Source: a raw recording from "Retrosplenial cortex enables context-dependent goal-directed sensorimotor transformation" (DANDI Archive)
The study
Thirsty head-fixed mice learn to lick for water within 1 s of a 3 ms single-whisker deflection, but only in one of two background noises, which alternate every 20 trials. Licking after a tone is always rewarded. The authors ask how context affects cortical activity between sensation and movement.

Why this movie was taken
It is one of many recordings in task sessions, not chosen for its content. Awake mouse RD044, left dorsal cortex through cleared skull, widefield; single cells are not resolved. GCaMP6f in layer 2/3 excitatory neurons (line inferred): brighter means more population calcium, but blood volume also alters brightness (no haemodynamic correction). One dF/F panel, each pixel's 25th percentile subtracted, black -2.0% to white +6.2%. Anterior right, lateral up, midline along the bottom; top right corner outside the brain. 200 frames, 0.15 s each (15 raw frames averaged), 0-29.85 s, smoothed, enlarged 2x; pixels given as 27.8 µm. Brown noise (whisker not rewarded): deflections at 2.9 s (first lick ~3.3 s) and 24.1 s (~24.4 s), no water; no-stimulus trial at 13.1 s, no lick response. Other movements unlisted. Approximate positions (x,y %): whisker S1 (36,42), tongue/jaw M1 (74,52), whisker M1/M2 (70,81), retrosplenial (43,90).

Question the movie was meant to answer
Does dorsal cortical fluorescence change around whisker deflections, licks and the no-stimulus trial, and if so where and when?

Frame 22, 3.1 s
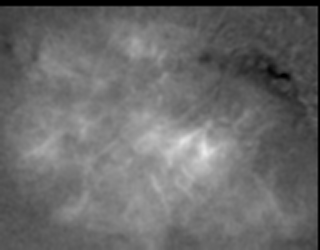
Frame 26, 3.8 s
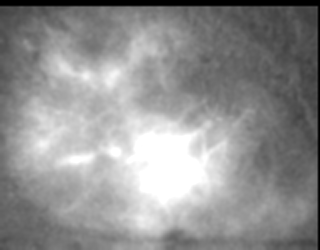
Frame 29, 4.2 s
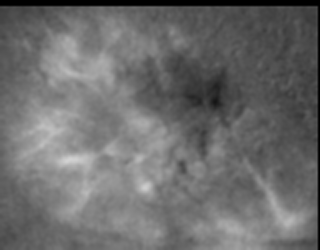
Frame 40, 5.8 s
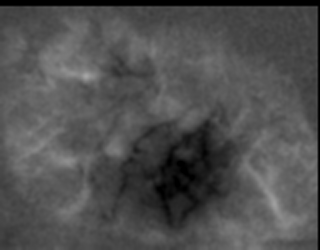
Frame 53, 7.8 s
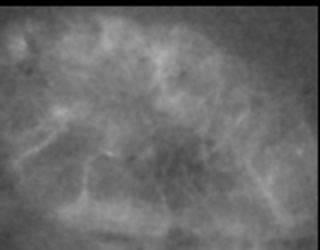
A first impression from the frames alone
The edge streak is dark in relief-marked bouts but bright in bouts that seemed movement-free. Seen: a thin structure at the anterolateral edge is dark at 3.1-3.3, 8.0 and 20.4 s, with relief texture. At nearly the same place a branching structure is bright at 16.2-16.4 s and faintly so at 28.1 s, when relief texture is absent. The notes do not mention this reversal. Inference: the brain or an edge vessel may shift in the opposite direction, or lose blood, in the second group. If so, those bouts were not movement-free; they may be a different kind of movement, such as postural relaxation or retraction. This would change the reading of why hyperaemia followed only some bouts.

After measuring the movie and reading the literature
Edge streak flips sign between kinds of bout
In one mouse, a small streak at the front edge of the imaged brain goes dark when the picture visibly shakes and weakly bright at five quieter moments; this is probably a small local shift or blood change at the edge rather than a brain signal, and its cause was not tested directly.

What could not be tested comes first: neither raw frames nor body and jaw video were available, so the cause and the kind of movement are inferred.

What is seen is firm. A thin structure at the anterolateral edge turns dark at the onset of 4 of 4 relief bouts (3.3, 8.1, 20.4, 24.3 s) and bright in 5 low-relief events (11.4, 16.2, 18.15, 22.8, 28.1 s). Bright and dark shapes overlie each other within 0-2 display pixels in 5 of 5, and all five exceed every quiet window. A mask from only two relief bouts gives the same signs. A different vessel is excluded. The second session of this mouse has the same streak, with two clean bright events. It was not found in two other GCaMP mice, and the GFP movies gave no clean repeat. The claim is therefore limited to one mouse.

The reader's first cause, an opposite shift, was tested with texture outside the brain. Injected reversals of the needed size were recovered in 37 of 37 windows. The real texture reversed by 8% at 16.2 s and 4% at 18.15 s, where the streak reversed by 35% and 22%; at 28.1 s it was 17% against 26%. A simple reversed rigid shift thus fails for the strongest events but may explain much of 28.1 s. Against a purely local account, streak and texture correlate across low-relief windows (r 0.52).

Were those bouts really movement-free? Probably not, but the evidence is moderate. A line outside the brain also brightens in 4 of 5 events, one of them used to choose its pixels; it fails at 22.8 s and in the second session. Cortex-wide maps resemble the relief bouts above the quiet 95th percentile in 5 of 5. The size of the paramedian rise, however, is unremarkable in 3 of 5.

The best account is a local non-neuronal change, either edge tissue shifting, tilting or defocusing or an edge vessel losing blood (about 65% together). Weaker flank reversal and a halo at 16.2 s favour a brightness change; no measurement here separates the two. The percentile baseline sets the zero but cannot produce both signs, clipping slightly understates the dark depth, and averaging could hide brief jitter.

The paper does not discuss this in the parts read. That licking and locomotion move the brain, and that blood alters fluorescence, is known (PMC12119086). Only the sign reversal at one edge structure is left as new. It is a caution against using relief texture alone to call a bout movement-free.

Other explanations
1. Whole-field rigid shift in the opposite direction (the reader's first idea), about 20% as the main cause. For: the outside-texture slope is negative in 5 of 5 events (-0.08, -0.04, -0.17, -0.08, -0.11 at 16.2, 18.15, 28.1, 22.8, 11.4 s), and 28.1 and 11.4 s lie beyond the clean null (37 windows, mean -0.011, sd 0.029, minimum -0.106); streak and texture correlate in low-relief windows (r 0.52). Against: injected reversals of 0.22-0.35 were recovered in 37 of 37 windows, but 16.2 and 18.15 s show about a quarter or less of what the streak needs. A relief-fitted predictor gives +0.185, +0.167 and +0.184 against observed +0.32, +0.26 and +0.19 at 16.2, 18.15 and 28.05 s: it accounts for 28.1 s, for about half to two-thirds of the other two at those first frames, and for less in the next frame. That predictor also absorbs a slow drift.

2. Less blood in an edge vessel, without movement (included above, about 25%). For: branching shape, diffuse halo (+0.29% at 16.2 and 18.15 s), flanks reversing less than core (-0.22 against -0.35 at 16.2 s). Against: the non-brain line flips in 4 of 5 events; the halo is absent at 28.1 s (-0.2%).

3. A different vessel or noise, under 5%: refuted by alignment and nulls.

4. Baseline subtraction, averaging or excerpting, about 5%: a fixed per-pixel offset cannot create transients of both signs, but it sets the zero, and slow drift could lend a weak positive bias. Event-minus-before differences remove the offset and the signs stay. Fifteen-frame averaging could hide brief jitter in the quiet bouts.

5. Local neuronal signal, about 5%: the streak is vessel-shaped and lies at the edge.

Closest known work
PMC12119086 (opened, passages) is the nearest: it states that body movements move the brain relative to the skull, with locomotion onset, chewing and licking the strongest drivers, and that vessel changes alter GFP fluorescence in two-photon and widefield imaging. Same: movement and blood artefacts in uncorrected fluorescence. Differs: no sign reversal of one edge structure between kinds of bout. What is left as new is only that detail, in one mouse.

PMC7318612 (not opened; abstract): correction of behaviour-linked z-motion in two-photon imaging.

PMC13313688 (opened): source paper; does not report this in the parts read.

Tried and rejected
Principal components of the outside texture as a motion estimate: slow drift between 13 and 20 s inflates absolute scores, so event-minus-before differences were used. A first null for the texture (sd 0.068) held a bout-contaminated window and was replaced (sd 0.029). In-brain vessel regions as a motion check gave mixed signs (-0.17 to +0.20; null sd 0.085-0.15), are confounded by calcium and blood, and do not support a reversed shift. Paramedian brightening as evidence of movement: dropped, within the quiet range in 3 of 5 events. My earlier statement that event maps correlate with lick bouts at 0.5-0.8 was too generous: single pairs run from 0.21 to 0.80. The edge line as a general movement marker: dropped, it failed in the second session. Three second-session events were dropped as contaminated by preceding relief. The automatic finder failed in PB191 and picked non-streak features in RD055. Displacement in micrometres was not estimated, and the hyperaemia claim was not tested.

